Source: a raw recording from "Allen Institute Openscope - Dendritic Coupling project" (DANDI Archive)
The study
Awake head-fixed mice expressing GCaMP6f in layer 2/3 or layer 5 pyramidal neurons watch Gabor sequences and natural movies, free to run on a wheel, while a dual-beam two-photon mesoscope images two depths of a visual area. The project asks whether coupling between apical dendrites and somata depends on how well visual input matches predictions.

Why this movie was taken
It is one recording of many, not chosen for its content, with movies in their habitual forward direction. Female mouse 621602 (Rbp4-Cre;Camk2a-tTA;Ai93, 164 days), layer 5 neurons, posteromedial visual area. GCaMP6f brightens as calcium rises with activity. Left: nominal 16 µm, aimed at apical dendrites. Right: nominal 305 µm, aimed at cell bodies. Planes are simultaneous; contrast is fixed but set separately, and a bright cell can ghost at the same spot in the other panel (crosstalk). Movies: 'flower' 0.8-9.8 s, 'worms' 10.8-19.8 and 20.8-29.8 s, 'flower' 30.8-39.8 s, 'Touch of Evil' from 40.8 s; blank screen between. Running is 0-1 cm/s. Clip 0-42.55 s, 160 frames, each averaging 3 raw frames (11.2 Hz); motion-corrected and denoised by the authors, gamma 0.7. Scale not recorded; view may be rotated or mirrored.

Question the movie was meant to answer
When and where does calcium change in each plane during familiar movies, and do changes in the two planes coincide?

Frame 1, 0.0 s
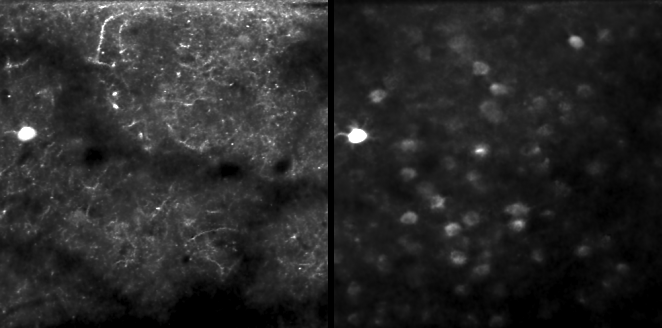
Layer 5 pyramidal neurons span most of the cortical depth: the soma sits deep, and an apical trunk rises to a branching tuft in layer 1, where long-range and feedback inputs arrive. In other work, back-propagating spikes carry somatic firing toward the tuft, while dendritic calcium spikes can push the soma into bursts; tuft branches can also act locally. The experiment asks whether the two compartments change calcium together as familiar movies begin and end.

At this moment the screen is blank, 0.8 s before "flower", and the animal is nearly still. Superficially, thin beaded dendrites form a dense mesh, with a few brighter, longer branches; dark bands and spots are probably blood vessels blocking light. Deeper, scattered somata glow dimly, several as rings because GCaMP6f is largely excluded from the nucleus, which suggests mostly modest calcium. One soma with visible proximal dendrites is far brighter, as is a small spot in another cell. One frame cannot tell recent firing from high indicator expression or chronically raised calcium. The bright soma's counterpart at the matching place in the dendritic plane is most likely crosstalk, so it is no evidence for coupling. Nor can these branches be assigned to particular somata.

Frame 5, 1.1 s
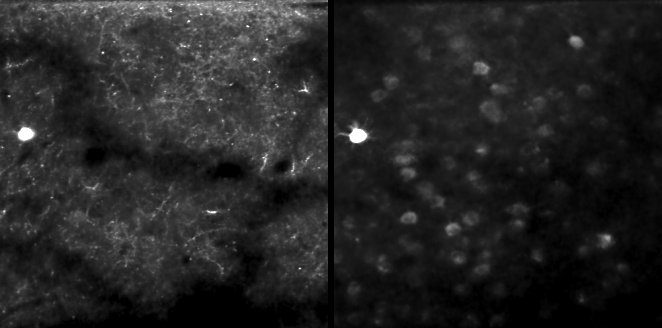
Several sets of layer 5 tuft branches trade places around the start of "flower", and the exchange begins on the blank screen. Two long, roughly parallel branches and nearby bright varicosities fade together by 0.5 s, so they were caught late in a transient; the shared decay suggests a common source, perhaps one tuft. Meanwhile a long curved branch elsewhere rises from 0.3 s, peaks at 0.5-0.8 s and is fading by 1.1 s. It therefore became active before any movie image. By 1.1 s a small star-shaped cluster, processes beside the vessel and a short segment light up.

Somata also take turns. The small bright spot fades with the two parallel branches, so it was largely transient calcium. One soma flashes at 0.5 s, another peaks near 0.8 s and a third brightens by 1.1 s, without clear matching ghosts in the dendritic plane. Rises on both sides of the onset are hard to call a visual response, and connection to the new branches is unproven.

The brightest soma stays saturated, but calcium in its proximal dendrites falls over this second, so its brightness is at least partly transient rather than only high expression.

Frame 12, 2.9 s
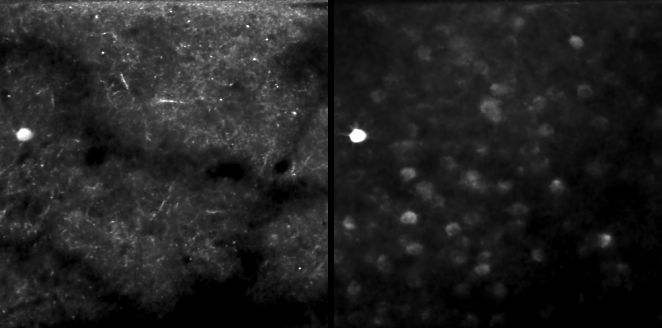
Layer 5 tuft branches fire in brief, staggered groups during "flower". The vessel-side branches and the short segment dim by 1.6 s; an oblique branch farther off lights at 1.9 s, and the earlier set brightens again with it by 2.1 s. Repeated co-activation favours one tuft, or a few sharing input, crossing this thin plane. The star-shaped cluster fades and does not rejoin, so it probably belongs elsewhere. As this group decays, two other branches rise from 2.4 s, peak near 2.7 s and begin to dim.

Somata also take turns. The one that peaked at 0.8 s has decayed, two others peak near 1.9 s, and another peaks at about 2.7 s. The soma that rose by 1.1 s falls to about half and then fires again, peaking higher at 2.4 s as the vessel-side branches are bright: the same cell is active alongside the same branches twice. That makes them candidates for one neuron, but with this many active cells, chance overlap or shared drive could explain it without direct coupling.

The brightest soma's proximal dendrites keep dimming, and its crosstalk ghost shrinks, so its calcium is falling while the soma itself remains saturated.

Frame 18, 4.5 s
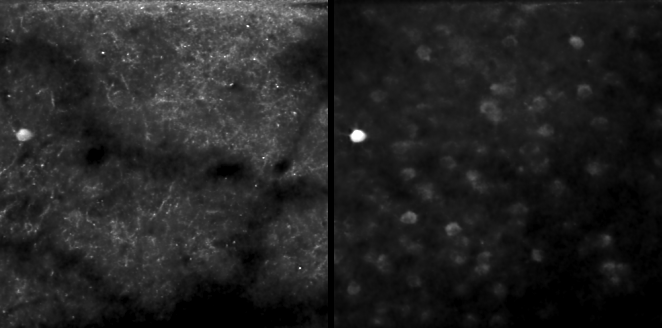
Layer 5 somata keep relaying brief activity through mid-"flower", while the tuft plane quiets by 4.5 s. The two branches active earlier dim by 3.5 s. A curved branch flares at about 3.2 s and is nearly gone by 3.7 s, and a separate short segment peaks near 4.0 s. Among the somata, one brightens sharply at 3.5-3.7 s as earlier ones decay; several more rise around 4.0 s and then fade, and another brightens by 4.5 s. The fast rise and slower decay suit short spike bursts reported by GCaMP6f. Staggered timing could reflect different preferred movie moments or ongoing activity; one showing cannot separate them.

The strongest apparent coincidence is doubtful: a patch in the tuft plane brightens with the 3.5-3.7 s soma at the matching position, so crosstalk is likely. The short segment overlaps in time with several somatic rises, but its parent cell is unknown. The brightest soma's ghost keeps dimming, suggesting that cell's calcium is still falling beneath display saturation.

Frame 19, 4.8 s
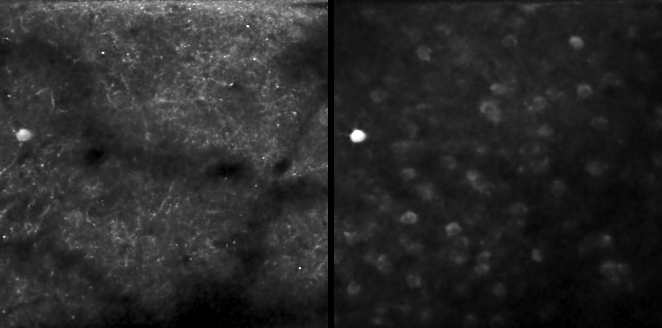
Tuft calcium stays quiet across most of the layer 1 mesh, but one small spot near the edge of the view brightens sharply by 4.8 s, having been inconspicuous at 4.5 s. The longer branches change little. The spot could be a varicosity or spine with local calcium, or an active branch crossing this thin plane steeply; without a visible continuation, these cannot be separated.

Among the layer 5 somata this is a lull with two small rises. A patch near the edge makes the largest gain, one deep soma brightens modestly, and several cells that fired at 3.5-4.3 s keep fading. The edge patch is close to the tuft spot in position and time but does not match its size or exact place, so neither simple crosstalk nor coupling is established. Both planes begin to look brighter overall, but the rise is at least as large over the dark vessels as over tissue, so it is stray light or detector offset rather than calcium.

The brightest cell and its ghost still fall, by roughly 5%, once that offset is discounted, so calcium clearance continues without a new burst.

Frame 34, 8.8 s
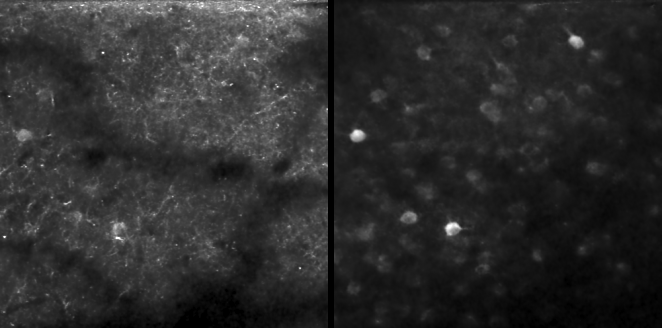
Layer 5 somata become more strongly active late in "flower", in successive groups rather than one population-wide surge. One soma peaks near 5.4 s, another near 6 s, two brighten near 7.0 s, several more near 7.5 s. One then jumps at 8.6 s and a second begins a strong rise at 8.8 s. Those last two have visible proximal processes, consistent with calcium entering dendrites near the soma, probably through back-propagating spikes.

Tuft activity also resumes in brief pulses: scattered segments light together at 5.1-5.4 s and are gone by 6.2 s, a thin branch flares at 7.2 s, and several short segments flare at 8.3-8.6 s. These last have largely faded by 8.8 s, leaving only faint fine branches, so the tuft pulse accompanies the first of the two late somata and precedes the second; parentage remains unknown. Matching soma-shaped patches at 7.0, 7.5 and 8.8 s are best read as crosstalk. The bright short bar beside one of them is already lit at 8.3 s, before that soma's jump, so it is a real dendrite.

The brightest soma is no longer saturated and dims visibly along with its ghost. Its calcium takes about 2 s or more to fall by half, far longer than in its neighbours.

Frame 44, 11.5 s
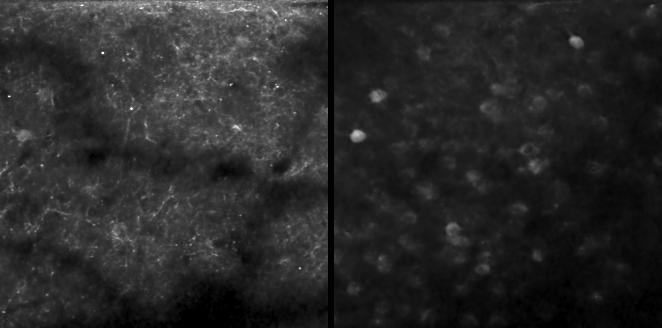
Layer 5 cells fire in two groups here, and the stronger tuft episode falls within the blank gap. Two short, thick tuft segments flare by 9.4 s, late in "flower", alongside two newly active somata. Both segments are much dimmer by 10.2 s. A different angled branch and a superficial branch then light up by 10.2 s, after "flower" ends. By 10.7 s several scattered segments join them, and three somata brighten, one as a ring with a thin process.

The rise precedes "worms" at 10.8 s, so that movie's image cannot have triggered it; a response to "flower" ending, anticipation or spontaneous activity remain possible. Most of the group fades by 11.5 s, after "worms" begins, while another soma and a small tuft segment brighten.

The planes therefore become active within the same half second, which fits coupling or shared input. The patches matching somata at 9.4 s and 10.7 s are probably crosstalk, but the thin segments lack soma-shaped counterparts and are better evidence of dendritic calcium. One soma dims, brightens again by 10.2 s, then fades, suggesting repeated firing.

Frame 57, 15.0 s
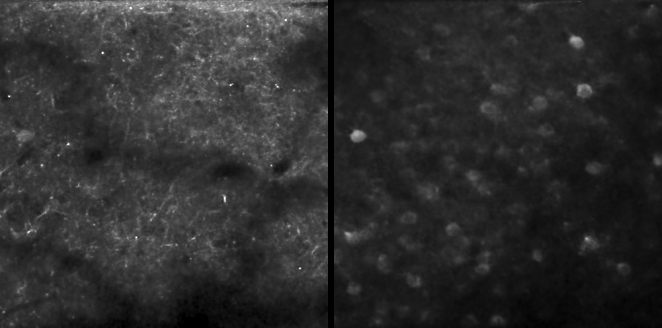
Layer 5 tufts go through a brief, widespread active episode early in "worms", while somata fire in overlapping succession. Several branches light by 12.0 s, and by 12.6 s segments across much of layer 1 are bright, including a long branch just above the vessel. One soma flares at 12.0 s; by 12.6 s a second joins and the already bright soma with a thin process brightens too. This is the clearest overlap between planes so far, but it could be coupling or shared drive. Soma-shaped patches at matching positions are probably crosstalk; the thin segments are not. The second showing, near 22.0-22.6 s, will test whether the movie drives it.

The tuft signal has largely collapsed by 13.4 s, while the two newly active somata decay over one to two seconds or more. Thin dendrites' large surface for their volume probably speeds clearance, though continued somatic firing could contribute.

Only short tuft segments flare afterward, at 13.9 and 14.5 s. Other somata still take turns, and by 15.0 s a ring-shaped soma and another farther away brighten over a mostly quiet tuft plane; their own tufts may lie outside it.

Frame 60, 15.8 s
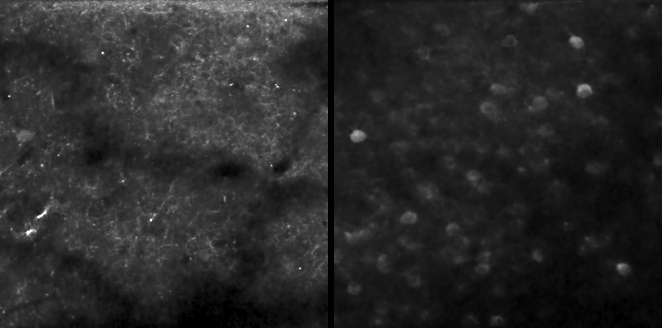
A local patch of layer 5 tuft becomes strongly active while most of the surrounding mesh stays quiet. Two neighbouring thick segments flare by 15.3 s and are still bright at 15.8 s, whereas the short segment below the vessel is nearly gone by 15.3 s. Thin processes around the pair were already faintly lit at 15.0 s and fade as the thick segments brighten, so calcium may have started in fine branches of the same tuft, though separate dendrites could also produce this order. The longer signal fits slower clearance from thicker branches or sustained local input.

Among the somata, the ring-shaped cell and the distant one brighten further by 15.3 s, then begin a slower decay; another peaks near 15.5 s as several others fade. The first two rise with the tuft pair, but no parentage is visible. The tuft-plane patch matching the ring-shaped soma at 15.3 s is probably crosstalk; the elongated tuft pair lacks such a matching soma.

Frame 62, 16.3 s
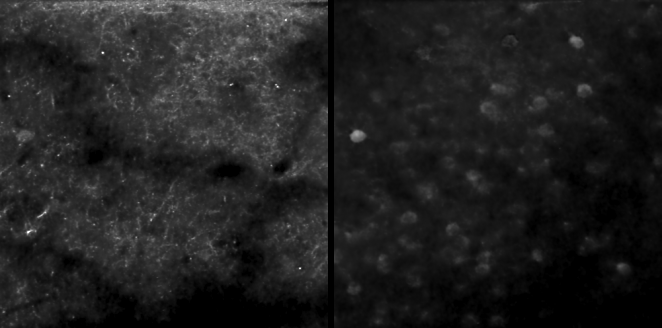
Layer 5 activity enters a lull about 5.5 s into "worms", as cells in both planes clear calcium with little new firing to replace it. The two thick tuft segments fade in parallel, clearly dimmer by 16.1 s and thinner by 16.3 s, though still brighter than the mesh around them. The shared decline strengthens the case for one dendritic event in a single tuft, and argues against input sustained beyond about 15.8 s. Clearance is probably by pumps and exchangers, with GCaMP6f's own decay slowing what we see.

The ring-shaped soma, the distant soma and the one that peaked near 15.5 s dim over the same half second; only one other soma rises, faintly. Matching declines are weak evidence for coupling, because unconnected compartments also decay once input stops. Both planes also darken overall, but dark vessels and bright mesh lose nearly the same amount, so this is an additive drop in stray light or offset rather than lower neuropil calcium; the lull rests on individual cells and branches. The brightest soma and its ghost change little.

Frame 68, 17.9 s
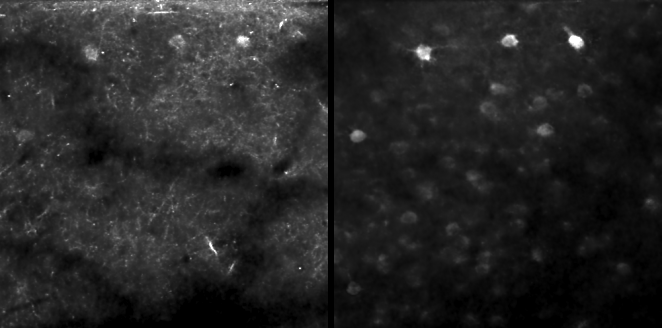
Layer 5 cells end the lull with a coordinated burst about 7 s into "worms". The earlier thick tuft pair fades into the mesh by 16.9 s, while one soma brightens modestly, dips, then rises again by 17.9 s. At 17.4 s short tuft segments near two parts of the view's edge, several of them the same ones that lit at 12.6 s, begin to glow, and one soma with a visible process starts to rise. By 17.7 s a lower branch and that soma are both bright. Two more somata follow, strong by 17.9 s: one fills what had been a dim, dark-centred outline, and another shows several radiating dendrites, consistent with strong firing that loads the proximal dendrites.

The tuft therefore does not clearly lead. The first soma rises within one sampling step, about 0.3 s, of the branches, and only the second and third come later. Shared drive, back-propagation or unrelated cells would all fit. Three tuft-plane patches match these somata exactly and are probably crosstalk; the elongated segments have no such match. The near-synchrony of the three somata suggests shared drive, which the second "worms" showing near 27.4-27.9 s can test.

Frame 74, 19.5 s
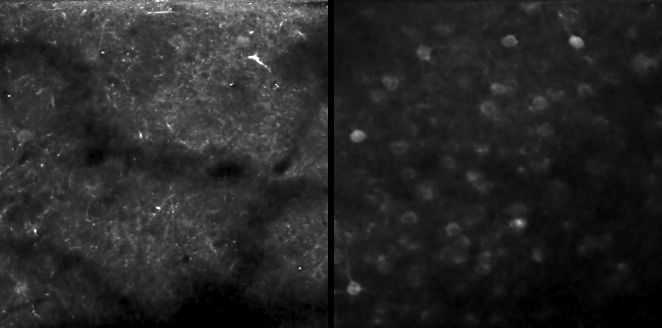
Layer 5 cells clear calcium from the coordinated burst while a new, staggered set becomes active late in "worms". The lower tuft branch is mostly gone by 18.5 s, but the three somata, near maximal at 18.2 s, decay more slowly. Two fall to well under half within about a second, whereas the third stays brighter with a process in view, so it may still be firing or hold more calcium. Their matching tuft-plane patches dim in parallel, strengthening the crosstalk reading.

At 18.7 s a long tuft branch and a small deep spot light together, and both fade by about 19.3 s. These are one of the parallel branches and the spot that were fading together at 0.0-0.5 s, so the pair has now been active together twice, a better hint of a shared cell than any single coincidence. The edge segments of the 17.4 s episode light again at 19.3 s, with a thick tuft segment that flares from 19.0 s.

At 19.5 s two somata brighten clearly, one with a thin process. Three separate thin tuft segments rise with the other in the same sample; they too were fading with that soma at 0.0 s. Parentage is still unseen, but repeated pairing argues against chance.

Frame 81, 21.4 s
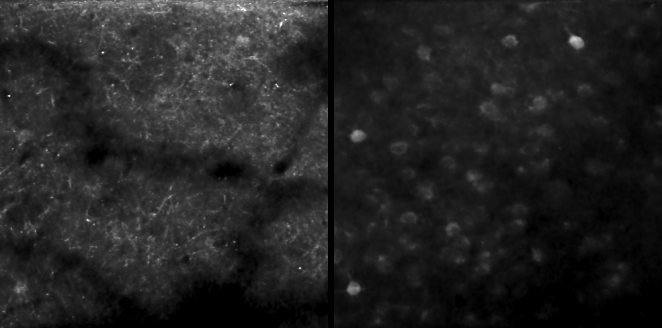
One layer 5 neuron fires strongly across the end of "worms" and into the blank screen, then recovers. Its soma surges by 19.8 s, is brightest near 20.1 s and returns to moderate brightness by 21.4 s. The brief filling of its proximal dendrites fits a spike burst, probably with back-propagation. The matching tuft-plane patch rises and falls with it, so crosstalk is likely. A compact tuft segment well away from the soma's position also flares, bright at 19.8-20.1 s and fading by 20.6 s. It is not a ghost of that soma, so it is a candidate branch of this neuron, although no trunk is visible.

The thick tuft segment fades by 20.1 s, before thin branches at nearly the same spot and several separate segments flare at 20.3 s, during blank. Two somata also brighten around 20.1-20.3 s. As with the earlier gap, this favours offset responses, anticipation or spontaneous activity over a response to the next movie.

An oblique tuft segment and a spot are already bright at 20.9 s, too close to the second "worms" onset to assign confidently to its image, and fade by 21.4 s. One soma re-brightens then over a quieter tuft mesh; restarting the movie has not yet evoked a population-wide response.

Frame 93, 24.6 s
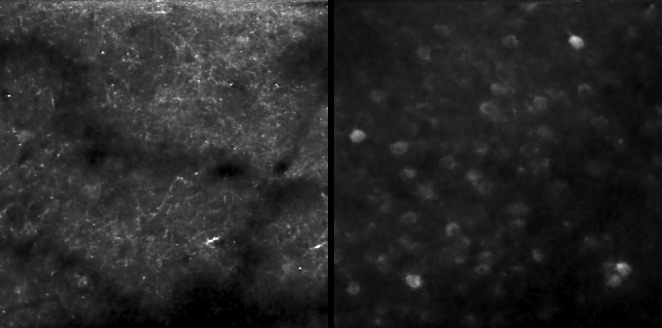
Layer 5 tufts again show an active episode early in "worms", but later and through different branches. At 22.5 s (1.7 s in) layer 1 is mostly quiet, whereas the comparable moment at 12.6 s was bright. Scattered branches flare at 22.8-23.0 s and mostly collapse by 23.5 s, and then a second, mainly upper group flares near 23.8 s as one soma peaks. The first group shows almost none of the branches that lit at 12.6 s, so the repeated images did not recall the same dendrites; internal state or a general effect of movie restart fits better.

One soma with a visible process, already bright at 9.4 and 17.9 s, surges by 21.7 s with its ghost, rises again at 22.8 s and slowly dims. It is a different cell from the one that was brightest at 0 s, which stays dim and steady here. Two or three other somata rise by 22.5 s, before the tuft flare, and others join at 23.0 s, including the one that fired with three thin tuft segments at 19.6 s; two of those segments light again with it.

By 24.6 s, one soma and a neighbouring pair light alongside two thick tuft segments. Faint patches matching those somata are probably crosstalk; the elongated segments are not, though their parent cells remain unknown.

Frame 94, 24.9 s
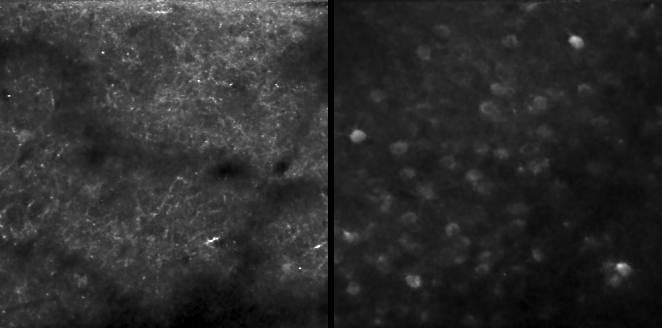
Layer 5 activity passes to another neuron about 4 s into the second "worms" showing, with no comparable new event in the tuft. A soma near the edge of the deep plane, barely visible at 24.6 s, is bright by 24.9 s. This abrupt rise fits a short spike burst. Its signal is lopsided, brightest at one tapered end, perhaps where a proximal dendrite leaves the cell or because the plane grazes the soma. A few other somata brighten more weakly, against a background that is rising in both planes as much over vessels as over tissue, and so is not calcium.

The two thick tuft segments persist but begin to dim. Of the cells that lit with them, the single soma and one of the pair also dim, but the other member of the pair keeps brightening slightly. The pair is therefore two independently firing cells, and this one's calcium outlasts the tuft segments it may own, as expected if a soma clears more slowly than thin dendrites or fires on after the tuft event. The newly active soma has no clear new branch to match it; its tuft may lie outside this thin plane, or its firing may not have invaded the tuft detectably.

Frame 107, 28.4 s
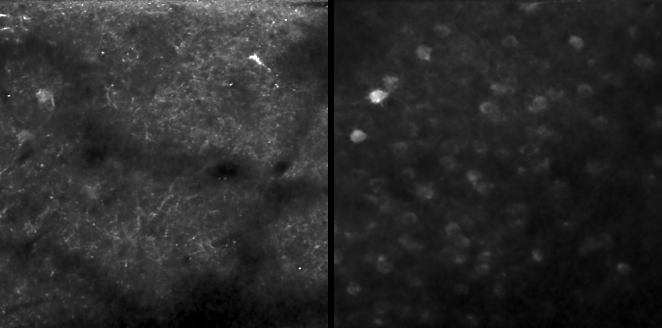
Two layer 5 tuft-soma pairings repeat during the second "worms" showing, the strongest hints of coupling so far. The two thick tuft segments and one soma of the neighbouring pair dim by 25.4 s, flare together again at about 26.0 s and fade by 26.8 s. The link is not obligatory, because the same soma fired near 15.5 s without these segments.

A second soma rises moderately at 26.8 s, falls back, then surges at 28.4 s with proximal dendrites visible. Short branches at the nearby edge of the tuft plane brighten faintly at 26.8 s and strongly at 28.4 s; they also lit when this soma fired near 7.5 and 10.7 s. Graded, repeated co-activation fits one cell firing weakly, then in a burst that loads its tuft. A thick oblique branch flares at 28.4 s too, but it stays dark at 26.8 s and flared at 19.3 s while this soma was quiet, so it probably belongs elsewhere; a neighbouring soma that brightens with it is another candidate. Soma-shaped patches at matching positions are crosstalk; these branches are not.

Of the earlier three-soma burst, one cell flares again near 27.8 s, within about 0.3 s of the same point in the movie, while the other two do not. That partial recurrence could be visual or chance.

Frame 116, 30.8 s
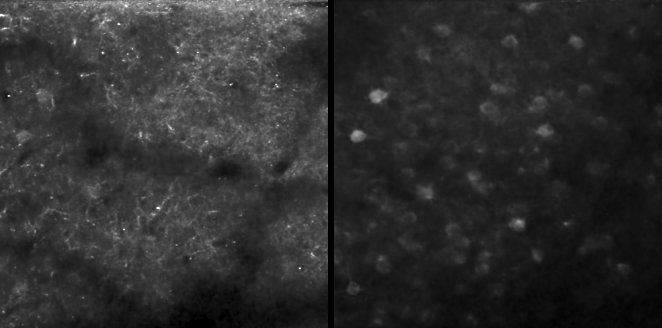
Layer 5 cells fire in sequence through the end of "worms", quiet partly during the blank, then reactivate as "flower" begins. The oblique tuft branch is nearly dark by 28.9 s while the soma that burst with it dims more slowly. Another soma surges at 29.2 s with radiating dendrites, consistent with a spike burst, and a second peaks at 29.4 s; both decay by 30.0 s. The first one's matching tuft-plane patch is probably crosstalk, and apart from a brief spot the tuft stays quiet.

At 30.8 s scattered tuft segments light together, one soma flares anew, and the earlier bursting soma rises again. This coincides with movie onset, leaving little time for a cortical response to the image, so anticipation, an offset response or spontaneous activity is likelier.

Both rising somata bring back their earlier companions. The edge branches brighten with the bursting soma, as at 7.5, 10.7 and 28.4 s, while the oblique branch stays dark. The other soma rises with the same three thin, separate tuft segments that accompanied it at 19.6 s. These segments lie far from the somata's own positions, so crosstalk cannot explain them; membership of one neuron is the simplest reading, though no trunk is in view.

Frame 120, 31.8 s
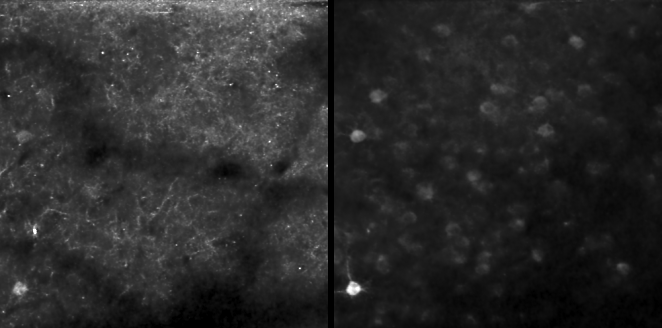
One layer 5 neuron fires a strong burst 0.5-1 s into "flower", while the activity that bridged movie onset dies away. Its soma, a dim ring until 31.3 s, is bright by 31.6 s and brighter by 31.8 s, when calcium also fills one long dendrite and several shorter ones, fitting back-propagating spikes. This delay allows a visual response, but no comparable burst came at this point in the first showing, and the same cell burst near 20 s as "worms" ended, so this image is not required.

A compact tuft segment, faint at 31.3 s, flares over the same half second. It is the segment that flared with this soma at 19.8-20.1 s, so the two have now burst together twice. That strengthens its claim to be a branch of this neuron, although no connecting trunk is visible and shared input would also fit. The soma-shaped tuft-plane patch is probably crosstalk, as is a small deep spot exactly matching the tuft segment, here probably leaking the other way.

Elsewhere, two somata peak near 31.0 s and decay, one taking its ghost with it; another flashes only around 31.3-31.6 s. Most onset tuft segments fade by 31.8 s, faster than some somata.

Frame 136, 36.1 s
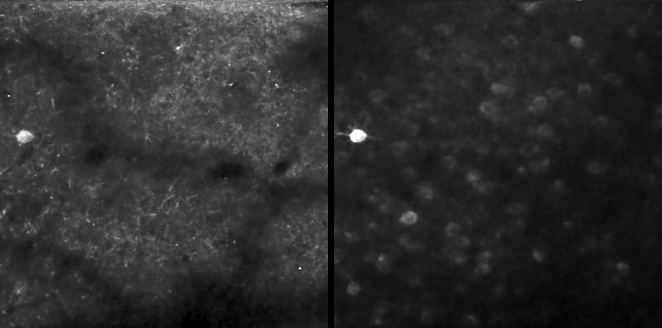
Layer 5 activity shifts from a brief, widespread tuft episode to somatic bursts beneath a nearly silent tuft plane. From 32.1 s, about 1.3 s into "flower", an angled branch and scattered segments light up, peaking near 32.4 s as two somata brighten with a smaller patch of deep signal. Most of the tuft signal collapses by 33.2 s. These are largely the branches that lit at 12.6 s during "worms", with one of the same somata, and not the two that peaked at this point in the first "flower". A recurring dendritic group is therefore being recruited, but not by a particular image.

The earlier bursting neuron is brightest near 32.4 s, then clears calcium over seconds. Its candidate tuft segment fades faster, nearly gone by 33.2 s, as thin dendrites do.

At 34.0-34.3 s the soma that was brightest at 0 s surges, and three others rise with it, yet almost no tuft segment lights. It surges again by 36.1 s with proximal dendrites filled, indicating repeated bursts, and only its probable crosstalk ghost follows. One of the others fired with the 32.4 s tuft group but now fires alone, so spikes need not invade the visible tuft. At 36.1 s a ring-shaped soma and a short tuft segment also brighten.

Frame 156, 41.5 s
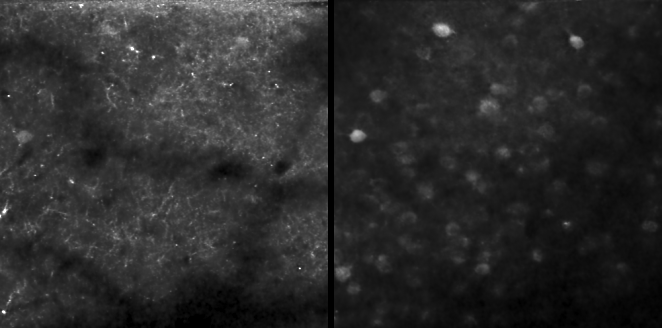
Layer 5 tuft and somatic activity mostly separate late in "flower", then rise together after "Touch of Evil" begins. The neuron that burst at 34 and 36 s, and its ghost, dim in parallel from 36.9 s as its proximal dendrites fade, so it is clearing calcium without another surge, roughly twice as fast as after 5 s. Near 37.2 s another soma fires with the edge branches that have accompanied it before. At 38.0 s scattered tuft segments flare while the deep plane shows mainly one small, brightly capped soma and a fainter patch; nearly all this is gone by 38.8 s. A second, smaller tuft pulse follows at about 39.1 s.

By 39.6 s a soma bursts and fills a process, yet the tuft plane adds little beyond its probable crosstalk ghost. It is the cell that rose at 8.8 s, late in the first "flower", about 0.7 s earlier in the movie. Because it also burst during both "worms" showings, that rough match is weak evidence for visual drive. It decays through the blank.

At 41.5 s, 0.7 s into the new movie, several somata brighten alongside thick edge branches and upper tuft spots. The delay permits a shared visual response, but one showing cannot exclude spontaneous activity, and only the new soma-shaped patch looks like crosstalk.

